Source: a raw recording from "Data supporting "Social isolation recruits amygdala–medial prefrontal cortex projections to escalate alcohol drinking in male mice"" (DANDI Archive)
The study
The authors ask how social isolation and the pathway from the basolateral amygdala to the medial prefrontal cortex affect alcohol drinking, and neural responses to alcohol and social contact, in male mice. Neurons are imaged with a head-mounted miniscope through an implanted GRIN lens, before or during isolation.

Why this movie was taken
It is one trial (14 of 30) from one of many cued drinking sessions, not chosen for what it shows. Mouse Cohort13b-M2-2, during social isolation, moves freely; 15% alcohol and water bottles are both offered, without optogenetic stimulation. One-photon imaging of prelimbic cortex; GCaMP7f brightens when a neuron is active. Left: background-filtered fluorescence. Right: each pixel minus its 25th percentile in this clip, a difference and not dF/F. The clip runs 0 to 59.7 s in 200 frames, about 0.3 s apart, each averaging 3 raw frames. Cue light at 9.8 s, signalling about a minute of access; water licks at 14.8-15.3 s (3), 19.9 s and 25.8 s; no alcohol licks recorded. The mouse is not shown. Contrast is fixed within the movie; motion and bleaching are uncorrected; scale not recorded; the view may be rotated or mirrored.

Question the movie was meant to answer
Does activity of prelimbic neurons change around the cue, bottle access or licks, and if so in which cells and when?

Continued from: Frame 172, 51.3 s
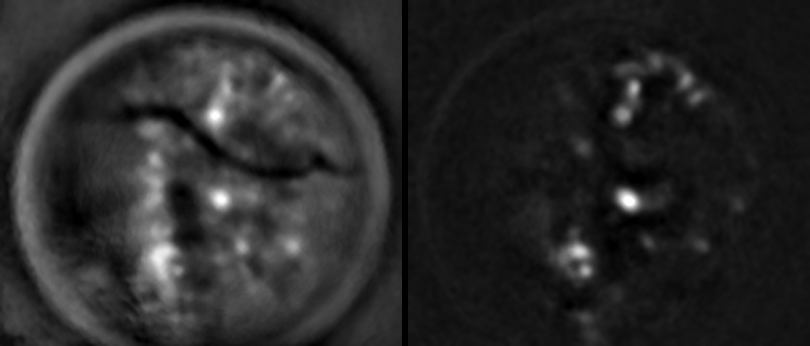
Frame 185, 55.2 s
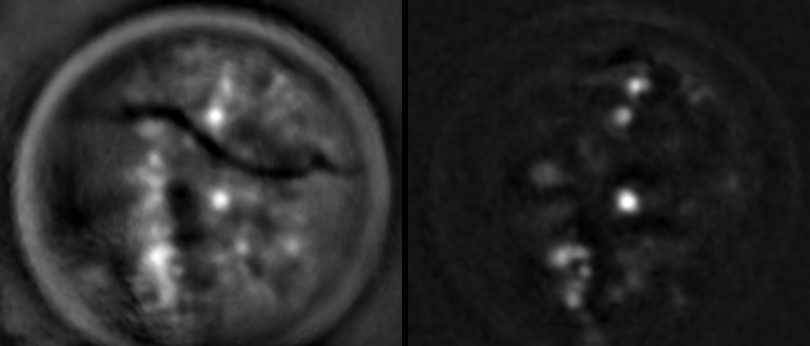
Prelimbic activity narrows around one persistently active neuron, 26 to 29 s after the last recorded lick. That neuron peaks near 52.2 s, then loses only about a seventh by 55.2 s, whereas most other cells here halve in two to five seconds, so it is probably still firing. The hazy patch beside it all but disappears, strengthening the case that the two are not one source.

On the opposite flank, two diffuse patches appear together at 52.5 s. The lower is nearly gone by 54.0 s, while the upper peaks around 53.1 s and fades more slowly, as out-of-focus cells with a brief shared input might. In the lowest cluster, the left member brightens at 51.9 s and outlasts its dimming neighbour, and a cell below joins from 54.0 s, breaking the ring pattern.

In the older pair across the vessel, the lower cell fires again at 53.4-54.0 s and the upper one brightens only from 54.6 s, so the two are driven separately. The flank spots near the rim fade smoothly over several seconds, as calcium clearing in neurons would; only the last drop of their arc, at 53.4-54.0 s, coincides with streaks of tissue movement.

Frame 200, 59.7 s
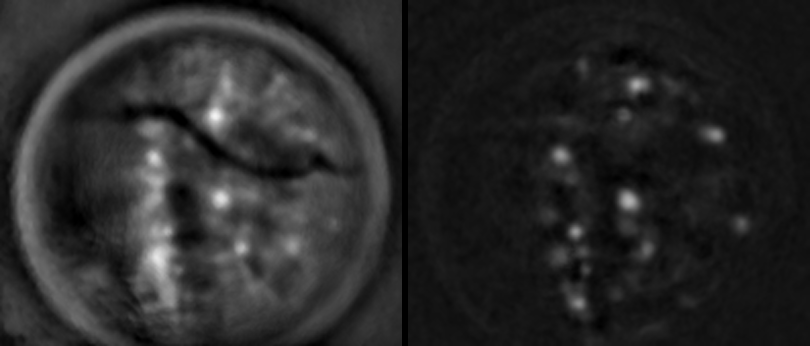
Prelimbic activity spreads again from one dominant neuron to a scattered set, about 30 to 34 s after the last recorded lick. Most telling, the edge cell that rose after every drinking event switches on again without one: it starts at about 57.0 s, levels off, then climbs from 59.1 s to roughly 40% of its earlier peaks by 59.7 s. Its firing is therefore not exclusive to water contact, and unseen approach, licking-like movement or spontaneous activity could all engage it.

The persistent neuron dims gradually throughout, and the older pair across the vessel and the lowest cluster also weaken overall, probably as firing slackens. Another cell near the rim, the one that fired twice after the second drinking event, appears by 58.2 s, peaks around 58.8 s and eases. Between 58.8 and 59.7 s, two compact cells emerge on the opposite flank, the one nearer the vessel also brightening in the filtered view; it is the cell that joined after the first bout. These staggered onsets argue against a single shared pulse, though a small tissue shift may sharpen the last two.

The clip ends before access should close. It shows turnover without a field-wide cue response, and one candidate water-related cell that needs testing across trials.

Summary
Prelimbic neurons integrate amygdala and other inputs with information about cues and actions, and GCaMP7f reports their firing as calcium rises that outlast the spikes. Here, small sets of neurons take turns being active. Turnover is already under way before the cue (0-8.7 s), as the network runs on spontaneous activity or unseen behaviour. No field-wide surge follows the 9.8 s cue, but the densest or nearly densest run of new onsets in the clip comes at about 10.5-12 s. Two cells dominate by 14.4 s, just before the first licks, then fade at different times. An edge cell rises after each drinking event (from 15.3, 20.1 and 26.4 s), each time within about 0.6 s of a lick, and declines from about 28 s. Without further licks, activity keeps moving through the field, and neurons used earlier return: the cell dominant before the cue at 42-47 s, the one brightest around drinking at 47-49 s. One neuron rises from about 48 s and stays active to the end. From 57 s the edge cell fires again without a lick. Slow ramps suggest repeated firing; most declines halve in two to five seconds, so fading cells may simply be clearing calcium after firing has slackened. Tissue movement is slight but clouds the faintest changes near the vessel and rim.

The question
The movie answers this partly. Individual neurons change around the cue and licks, but cause is not established. About seven to twelve sites start rising in the 1.5 s from 10.5 s, against at most three to five in any 1.5 s before the cue, which favours a cue- or approach-related recruitment. Runs almost as dense occur at other times, near 19, 27 and 42 s, and single trials from this mouse before isolation and from another mouse show no clear excess. The pair prominent at 14.4 s rose after the cue and before licking, which fits approach. The edge cell is the best water-related candidate: its rises at 15.3-18, 20.1-21.6 and 26.1-27.9 s are far larger than any other site's after all three events, and about 1% or fewer of random timings do as well. Licking modulates many prelimbic neurons in rats (PMC3622888). Yet the cell was picked after the fact from three events, it fires again from 57 s, roughly 31 s after the last lick, and no site in the same mouse's earlier water-licking trial follows the licks this way. Cue and access effects cannot be separated, alcohol responses are untested because no alcohol licks occurred, and one trial cannot show an effect of isolation.

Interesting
1. At 59.7 s several sites used between 15 and 30 s are active together again, including the edge cell and the cell that joined it after the first bout. They could form a recurring ensemble expressed with or without drinking. The resemblance to 26.4 s is above most distant moments, but then several were only fading from separate onsets, so confidence is low. After motion correction and cell extraction, co-activity across trials could be compared with time-shuffled traces and tracked behaviour.

2. Activity sometimes passes between touching neurons, as at 42.9-46.8 s, and near neighbours often diverge. Across the clip, however, cells that switch on within two seconds of each other are no closer together than chance, so this is not a general rule of spread, and overlapping sources or background filtering may mimic some handovers. I am fairly sure of the divergence, not of its mechanism. Two-photon imaging with interneuron silencing would test whether local inhibition or different inputs separate them.

3. One neuron rises from about 48 s, peaks near 52 s and keeps half its signal at 59.7 s, a slower fall than most others show, long after licking. This suggests sustained firing, perhaps reflecting a behavioural state. Confidence is moderate for prolonged activity and low for its meaning. Electrophysiology with synchronised video could reveal spike patterns and the accompanying behaviour.

